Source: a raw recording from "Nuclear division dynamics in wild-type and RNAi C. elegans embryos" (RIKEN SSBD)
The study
A collection of 3D time-lapse DIC recordings of early C. elegans embryos, either wild type or with one gene silenced by RNAi, made to measure nuclear division dynamics.

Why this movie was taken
It is one recording of many, not chosen for what it shows, and may be uneventful. It films one embryo after RNAi of C23G10.8; how and when the RNAi was given is not stated. Imaging is label-free DIC, so there is no marker and grey levels do not report any molecule. The six panels (three across, two down) are focal planes of the same embryo, 3.5 µm apart, in reading order; a nucleus can pass from one panel to the next. Scale 0.158 µm per pixel, apparently for the 1200 by 800 file. Anterior is not marked. There are 171 frames, 40 s apart, 0 to 113.3 min from the start of recording; time since fertilisation is not recorded. 132 frames are missing and black, leaving about 39 usable, so events can fall in gaps. Each frame was shrunk and divided by its median brightness, so overall brightness cannot be compared over time.

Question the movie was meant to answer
When and where do nuclei divide in an early embryo after C23G10.8 is silenced, and does this differ from wild type?

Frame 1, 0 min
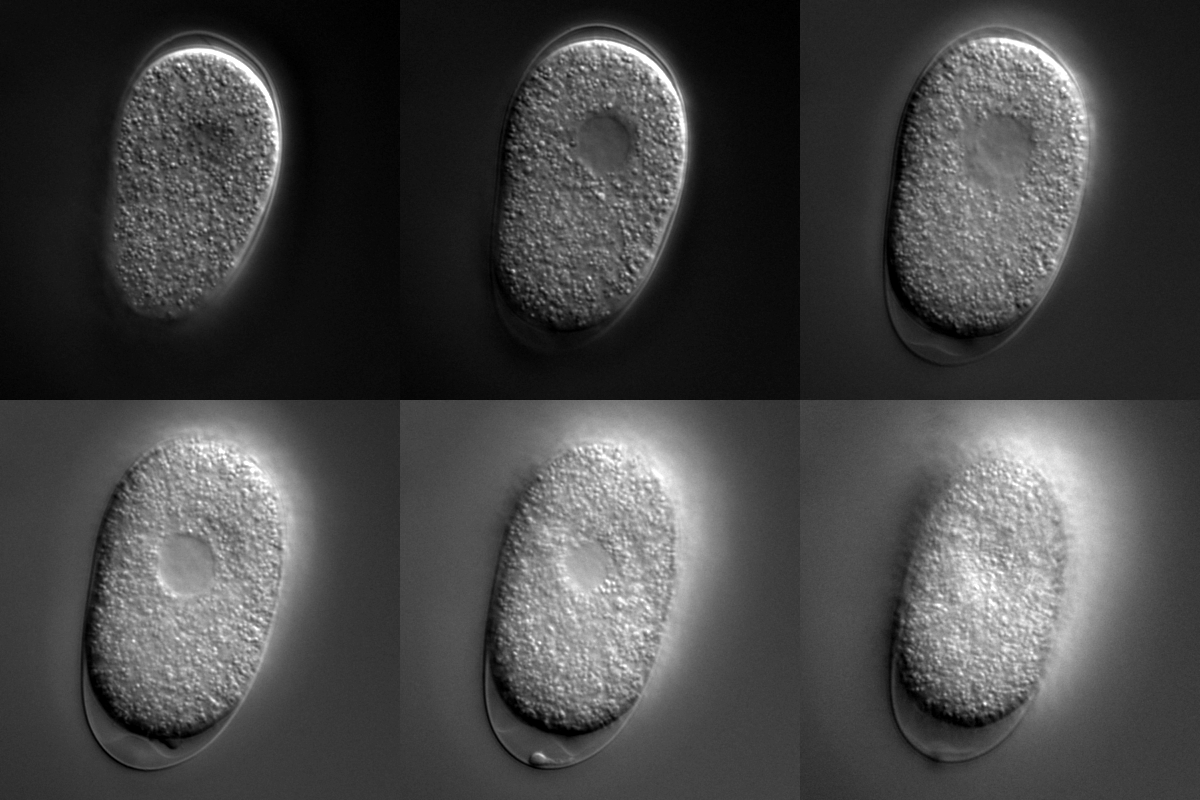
This is a one-cell C. elegans embryo, P0, inside its eggshell, with its maternal and paternal genomes still in separate pronuclei. Yolk granules and other organelles give the cytoplasm its grainy DIC texture, and the pronuclei stand out as smooth discs because they exclude them. One lies in the second and third planes, the other mainly in the fourth and fifth. They partly overlap in outline, so they are close together or already touching at different depths, and no furrow or spindle is visible.

In wild type, sperm-derived centrosomes and their microtubules bring the pronuclei together in the posterior half. The complex then centres and rotates, the envelopes break down, and one spindle divides P0 unequally into a larger AB and a smaller P1, which divides later.

Here the pronuclei sit off-centre, and a small body resembling a polar body lies in the space beyond the opposite end of the cell. That end is therefore probably anterior, and the pronuclei would be meeting on the posterior side, as expected before centration.

The recording tests whether silencing C23G10.8 changes the timing or placement of these divisions. Two intact pronuclei this close show that migration has largely worked so far; they cannot show how strongly the gene was depleted.

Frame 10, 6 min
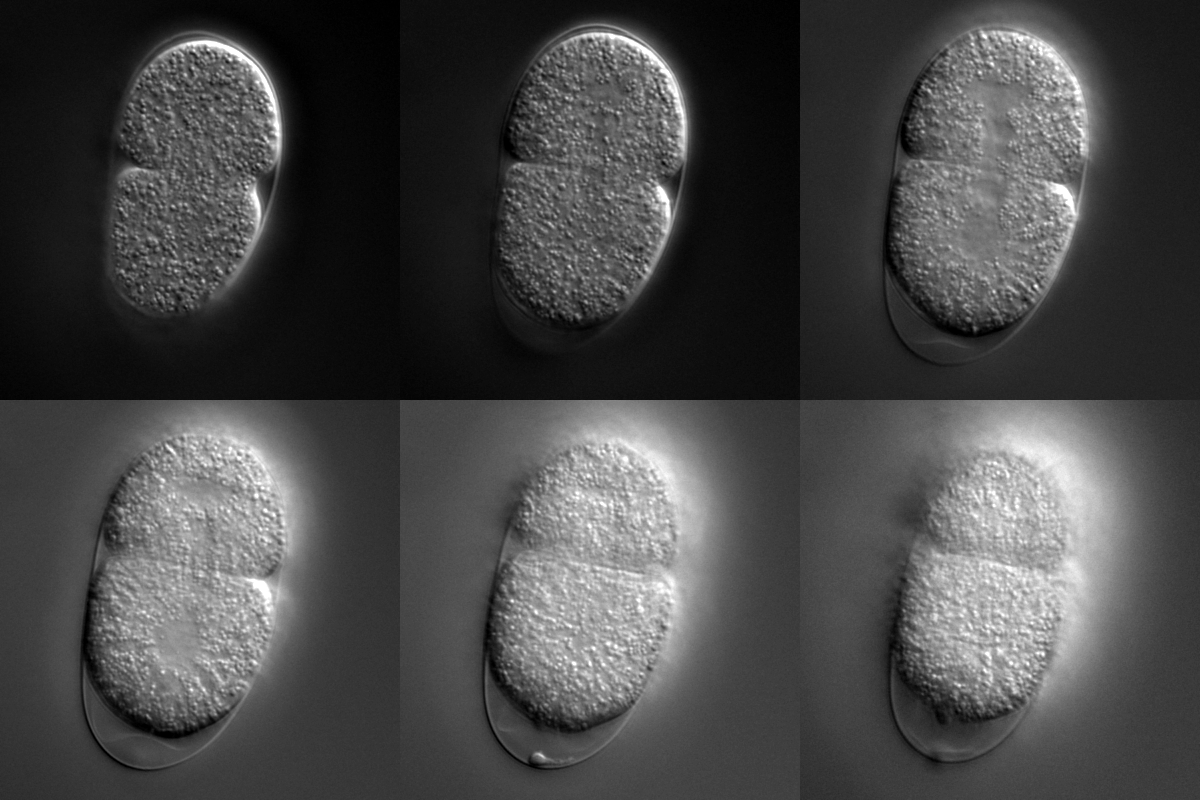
P0 is dividing into two unequal daughters and is now in late anaphase or telophase. In the missing frames its pronuclear envelopes broke down and one spindle formed and separated the chromosomes. A furrow cuts in from both flanks, and the new membrane crosses much of the cell. In the third plane a granule-poor strip, probably the spindle midzone, still spans the division plane, so abscission is probably not complete.

The larger daughter lies on the polar-body side, supporting that end as anterior (AB) and the other as posterior (P1). Granule-poor regions mark the spindle poles, with granules in radial files around AB's, as expected where astral microtubules exclude and align organelles. P1's clearing looks flatter, AB's rounder. In wild type, unequal cortical dynein pulling displaces the spindle posteriorly and flattens that centrosome, so the same asymmetry probably operates here.

About six minutes from close pronuclei to cytokinesis suggests no gross delay, but the gap hides centration and mitotic timing.

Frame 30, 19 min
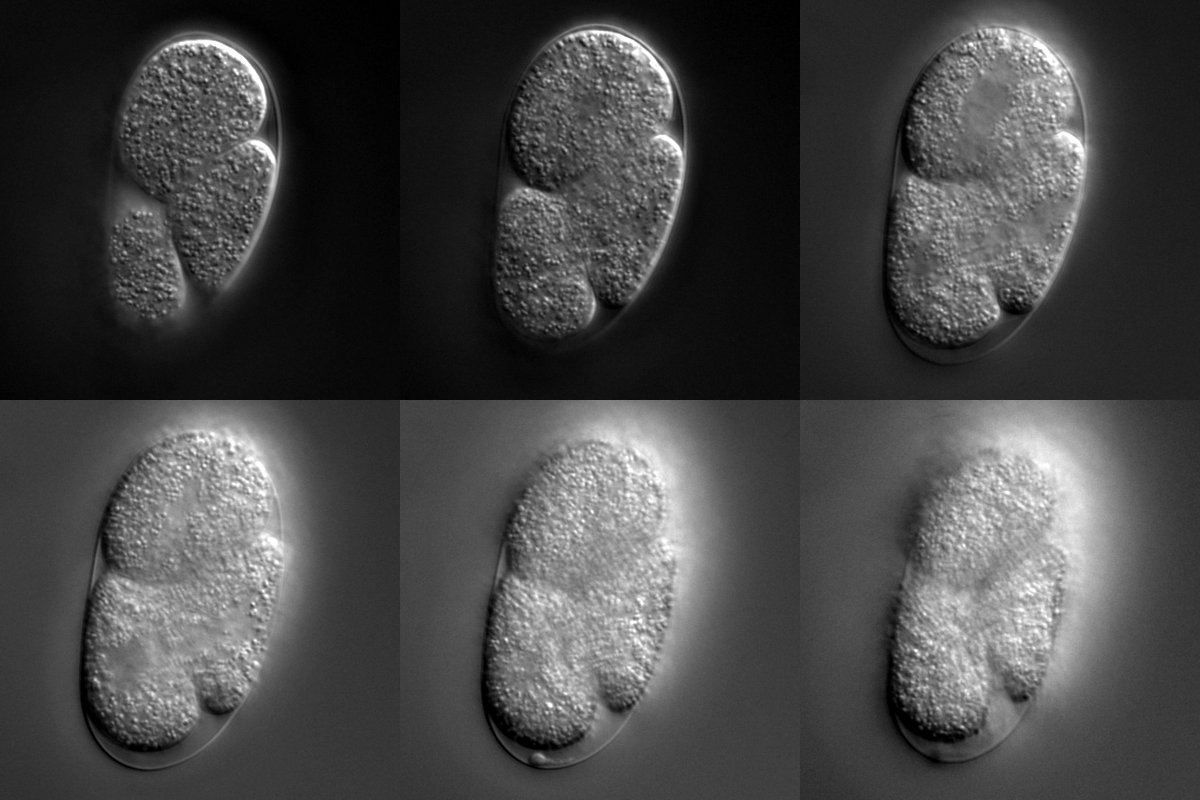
AB is completing cytokinesis while P1 is still in mitosis, so the daughters keep the normal order, AB first. Both completed P0's division and rebuilt round interphase nuclei by 13 min, P1's lying toward the posterior. AB's envelope then broke down in an unrecorded interval. Its furrow now cuts in from the anterior pole, separating the daughters in the first plane, while cytoplasm with faint fibre-like streaks, probably midzone, still joins them in the middle planes.

AB's spindle evidently lay across the long axis and skewed: one daughter slides back beside P1 (ABp) and the other stays anterior (ABa). In wild type, anaphase elongation inside the confining shell helps cause this skew, and ABp's side becomes dorsal.

P1 has lost its round nucleus for a more central, elongated clearing, probably a spindle near the long axis, as expected after its centrosomes rotate. Thirteen minutes between cleavages is roughly wild-type pace, but temperature and exact mitotic times are unknown.

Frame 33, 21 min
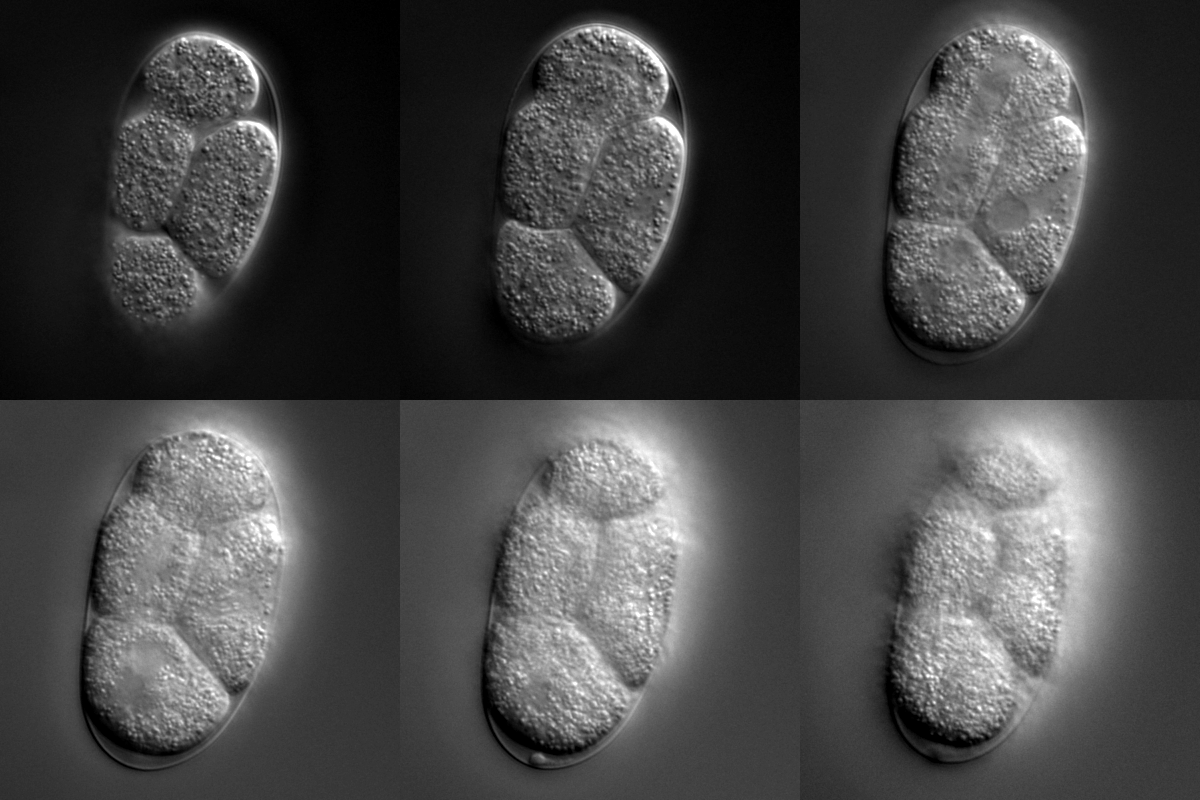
P1 is now completing its own cytokinesis, about two minutes after AB was caught furrowing, so the embryo is reaching the four-cell stage. P1's furrow has closed in the first plane and in the deep planes. In the second and third planes, P2 at the posterior pole is still joined to EMS by granule-poor cytoplasm, probably the spindle midzone. P2 looks smaller than EMS, as expected from an asymmetric division.

ABa and ABp are now separated by membrane in every plane and are leaving mitosis. ABp already has a round, smooth-edged nucleus in the third plane, while ABa's broader clearing is probably a nucleus still re-forming.

The cells have settled into a rhombus, with ABp on the presumptive dorsal side touching P2, and EMS opposite. In wild type these contacts let P2 signal to ABp through Notch and to EMS through Wnt. The short AB-to-P1 lag resembles wild type, so no division defect is evident yet.

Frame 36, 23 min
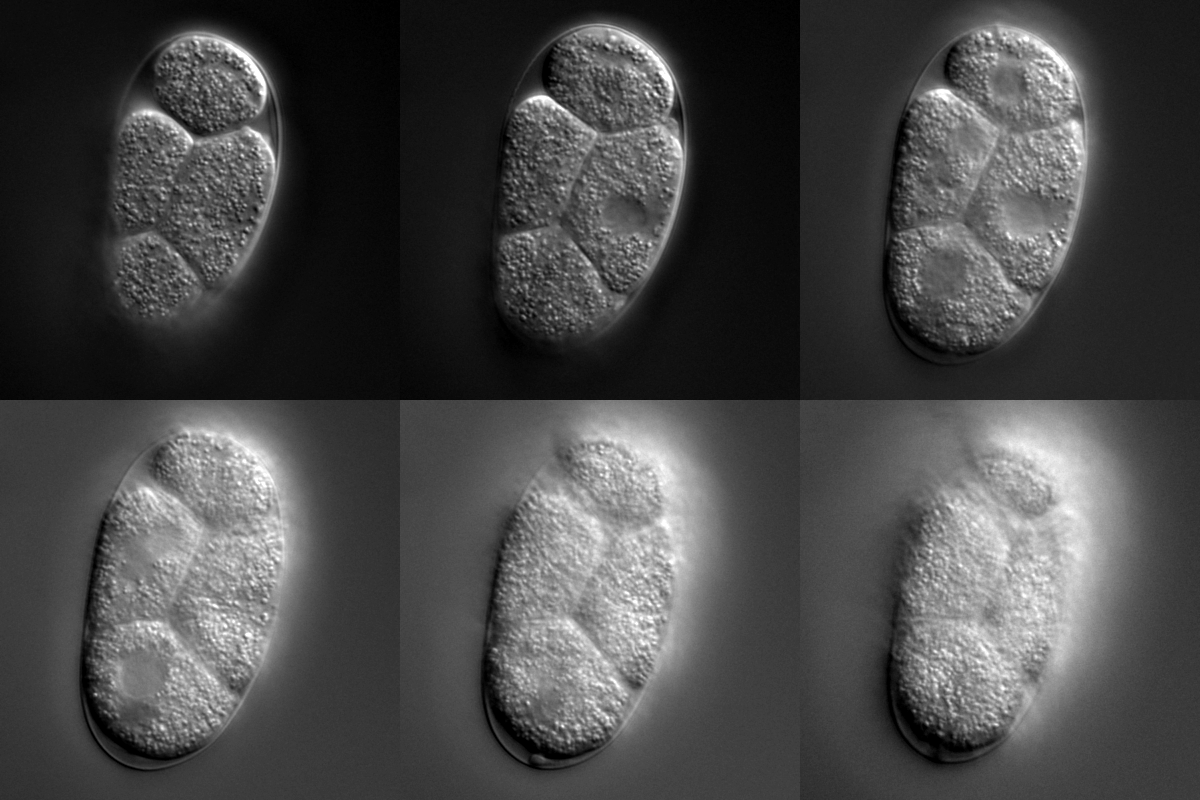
P1's daughters have sealed off from each other, completing the four-cell stage. The midzone-like cytoplasm that joined P2 to EMS is gone, and a membrane now separates them. Probably the spindle midzone disassembled as the furrow finished closing, though DIC cannot show abscission itself.

All four cells are rebuilding interphase nuclei. ABa and ABp, about two minutes ahead, have large round ones: ABp's now spans the second and third planes, and ABa's diffuse clearing has sharpened in the fourth. Nuclear import probably drives this growth. P2 has a smaller nucleus in the third plane, while EMS shows softer clearings near its P2 side, probably a nucleus still forming.

P2 has rounded up, opening a gap from EMS at the eggshell, and ABp now flattens broadly against it. P2 thus touches ABp and EMS but not ABa, the arrangement that in wild type restricts Notch signalling to ABp. No multinucleate cell or failed cleavage is evident after RNAi.

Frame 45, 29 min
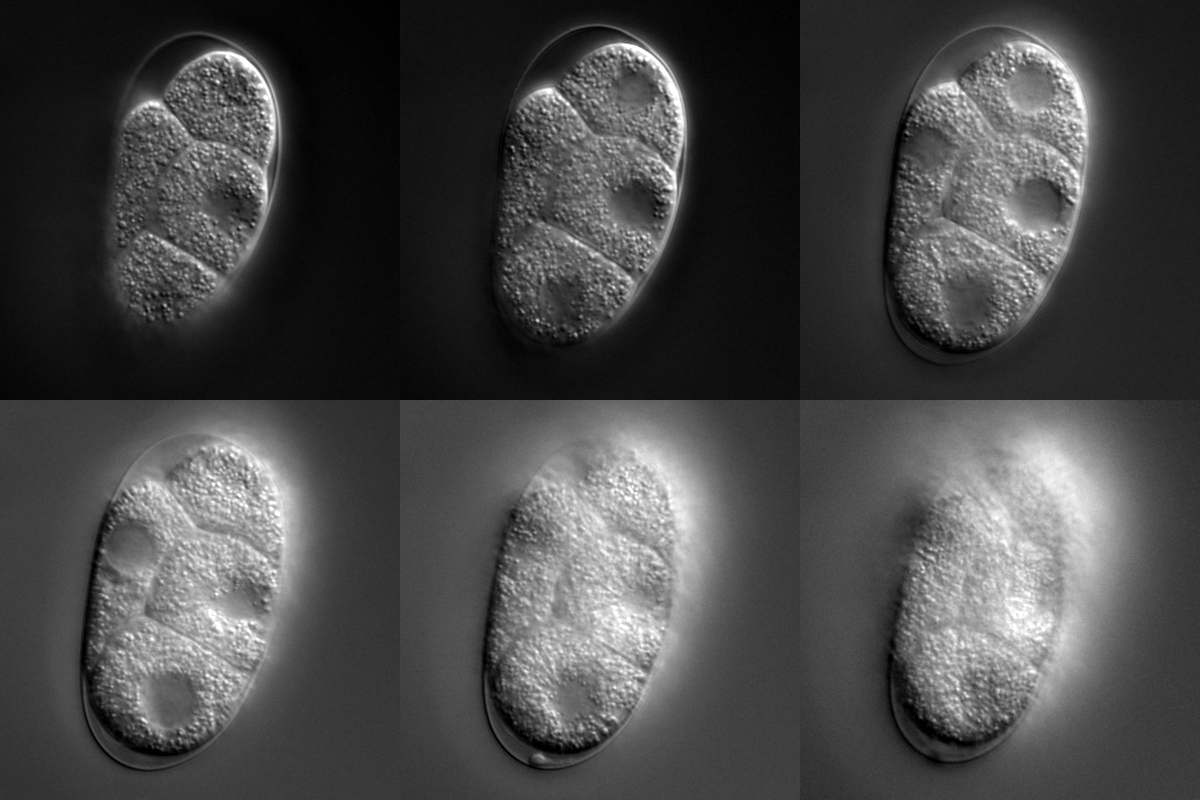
All four cells are in interphase or early prophase, with intact nuclei: EMS's soft clearing has become a smooth round nucleus in the third and fourth planes, and P2's has sharpened and enlarged. ABa's and ABp's nuclei are larger still and span at least three planes. Continued import and chromatin decondensation probably drive this growth while DNA replicates, but DIC cannot show S phase or early condensation.

EMS's nucleus lies toward the outer shell near P2, and ABp's toward the presumptive dorsal shell, so neither is central. No spindle is visible; EMS's centrosome rotation cannot be judged.

Little changed by 24 min; then P2 lost its rounded mitotic shape and settled dorsally against ABp, leaving more fluid space at the posterior pole. Relaxing cortical tension and spreading cadherin contacts probably explain this. P2 still touches EMS and ABp.

About ten minutes after AB's furrow, intact AB-daughter nuclei fit wild-type pace, with no obvious RNAi defect.

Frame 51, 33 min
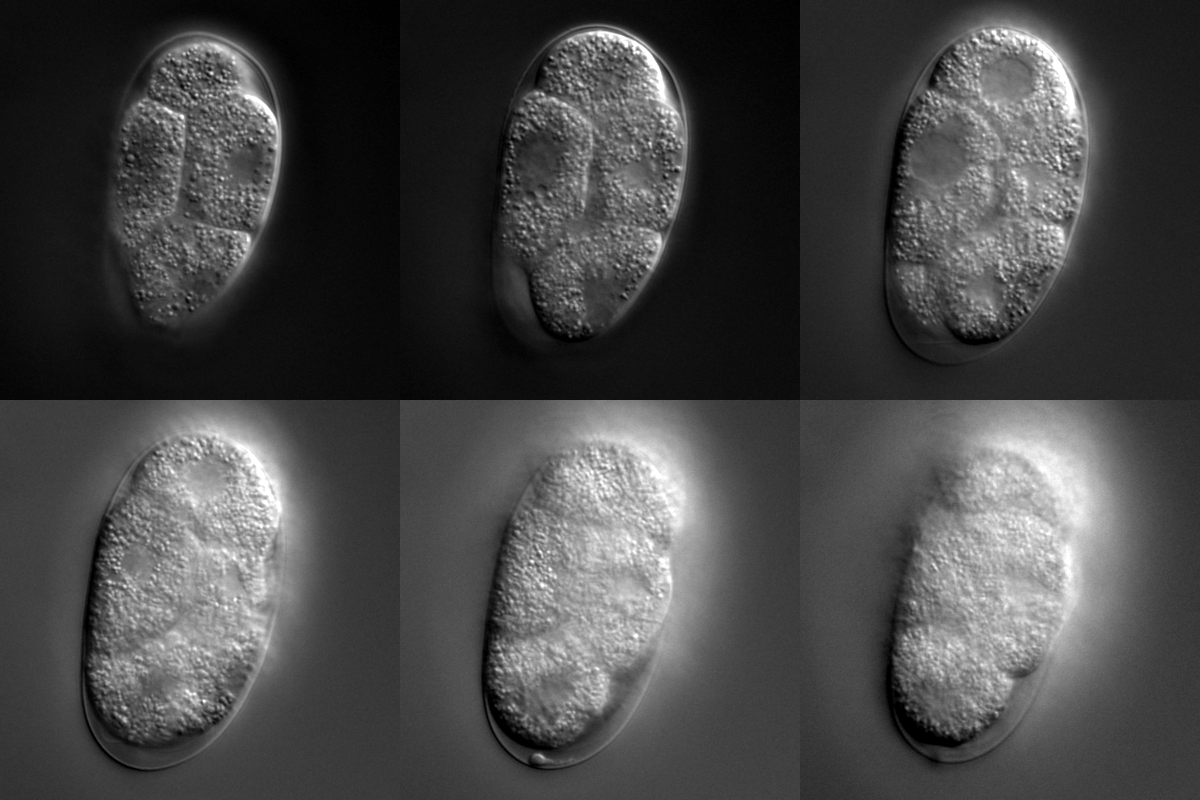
ABa and ABp have gone through mitosis in the unrecorded four minutes, taking the embryo to about six cells while EMS and P2 lag with intact nuclei. The large round AB-daughter nuclei are gone. Their cytoplasm is now partitioned differently in shallow and deep planes, with softer clearings in both that are probably re-forming nuclei or spindle-pole regions. Both spindles therefore lay largely along the depth axis, probably the left-right axis. Closure of these furrows is hard to judge because they lie nearly parallel to the focal planes.

ABa's daughters are offset: the shallow one leaves a gap by the ventral shell, the deep one a gap dorsally. In wild type, actomyosin-driven chiral skewing gives AB daughters left-right asymmetry, but the handedness of this view is unknown.

EMS's nucleus has enlarged and moved to shallower planes, consistent with late interphase or prophase. P2 now fills the posterior pole, probably pushed there by its neighbours. About 14 minutes between AB-lineage cleavages, in the usual order, still resembles wild type.

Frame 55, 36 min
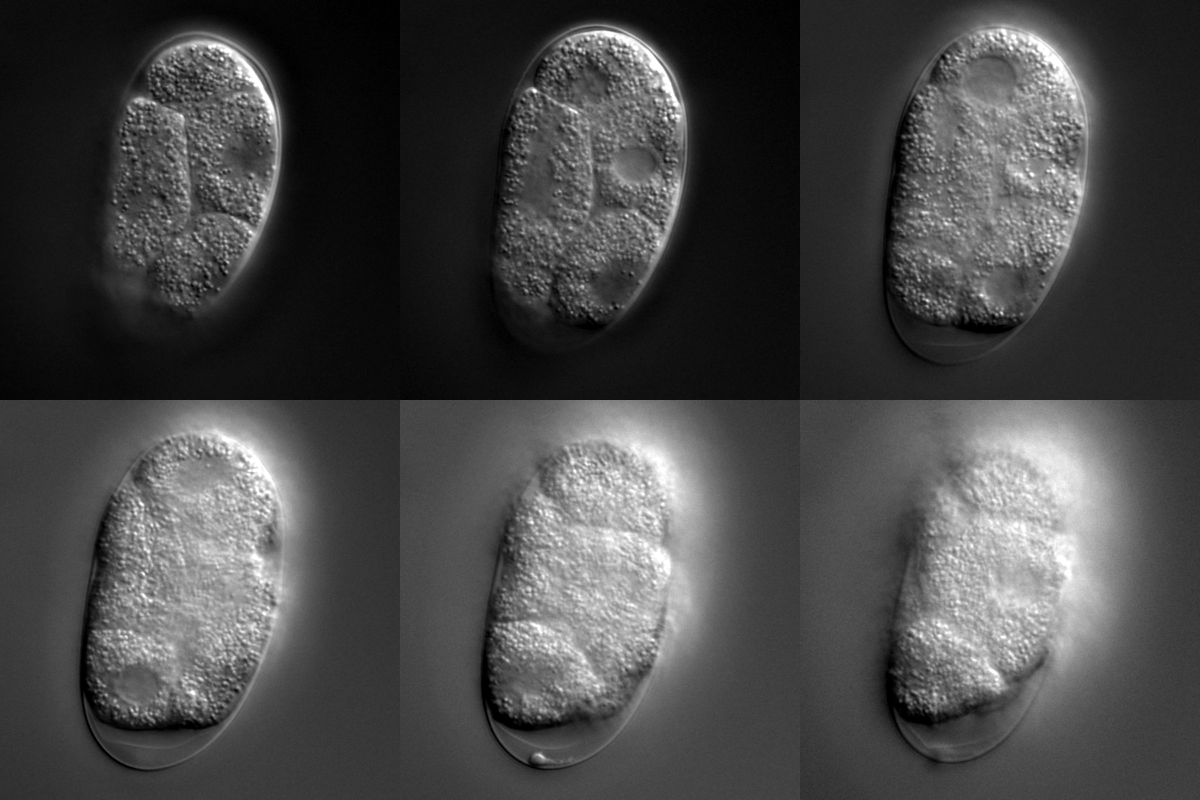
EMS has entered mitosis while the four AB-derived cells are rebuilding nuclei and P2 waits. EMS's large round nucleus is gone, replaced in the second plane by an irregular, granule-poor clearing stretched along the cell's anterior-posterior length. Its envelope has therefore broken down, and the clearing is probably a spindle near that axis. In wild type, Wnt and Src signals from P2 align this spindle for the MS/E division. No EMS furrow is evident.

ABa's two daughters now have distinct round nuclei, as does ABp's shallow daughter; its deep sister shows a softer clearing in the last plane. P2's smooth nucleus persists in the cell that fills the posterior pole, so mitotic order remains AB daughters, then EMS, as in wild type.

ABa's daughters have settled side by side across the anterior pole, the deep one ventral, and the deep ABp daughter has spread forward into the dorsal gap. Mitotic relaxation and cadherin contacts probably drive this spreading, leaving fluid at the anterior end.

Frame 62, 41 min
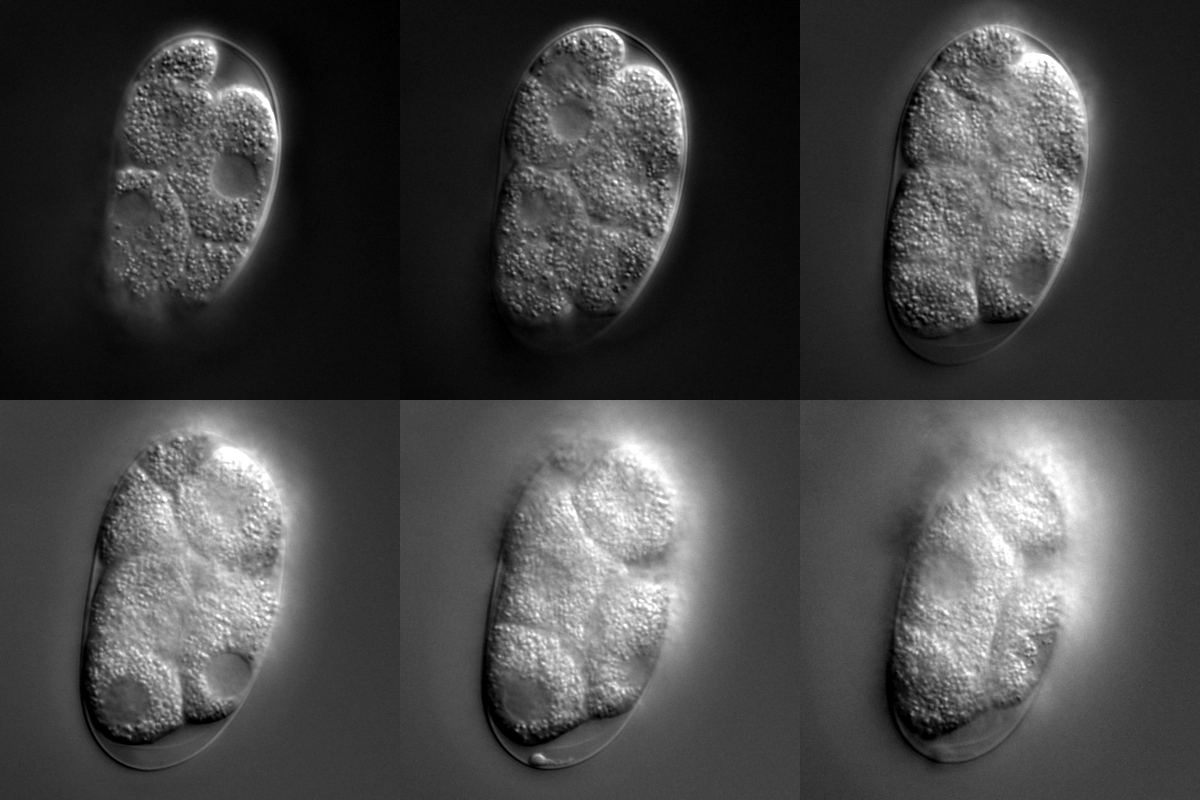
EMS has divided and P2 is now in cytokinesis, so the embryo is reaching eight cells in wild-type order: AB daughters, EMS, P2. At 37 min EMS's furrow cut in from the ventral shell, with E rounding up beside P2 and MS anterior. That confirms its spindle lay near the long axis, as expected if P2's Wnt and Src signals acted. By 41 min E has a sharp nucleus in the second plane and MS a softer one in the first two, so both are back in interphase or re-entering it.

P2 kept its nucleus at 37 min, then broke it down unseen. A cleft now opens at the posterior pole, and streaked cytoplasm in the third plane, probably midzone, still links a small ventral-side daughter beside E, probably P3, to a larger, deeper dorsal one, probably C. A lag of about four minutes after EMS is close to wild type.

The AB-derived cells keep intact nuclei. ABa's shallow daughter has moved its nucleus deeper and ABp's shallow daughter closer to the surface, so neighbours are probably repacking around these divisions; some rolling of the embryo cannot be excluded.

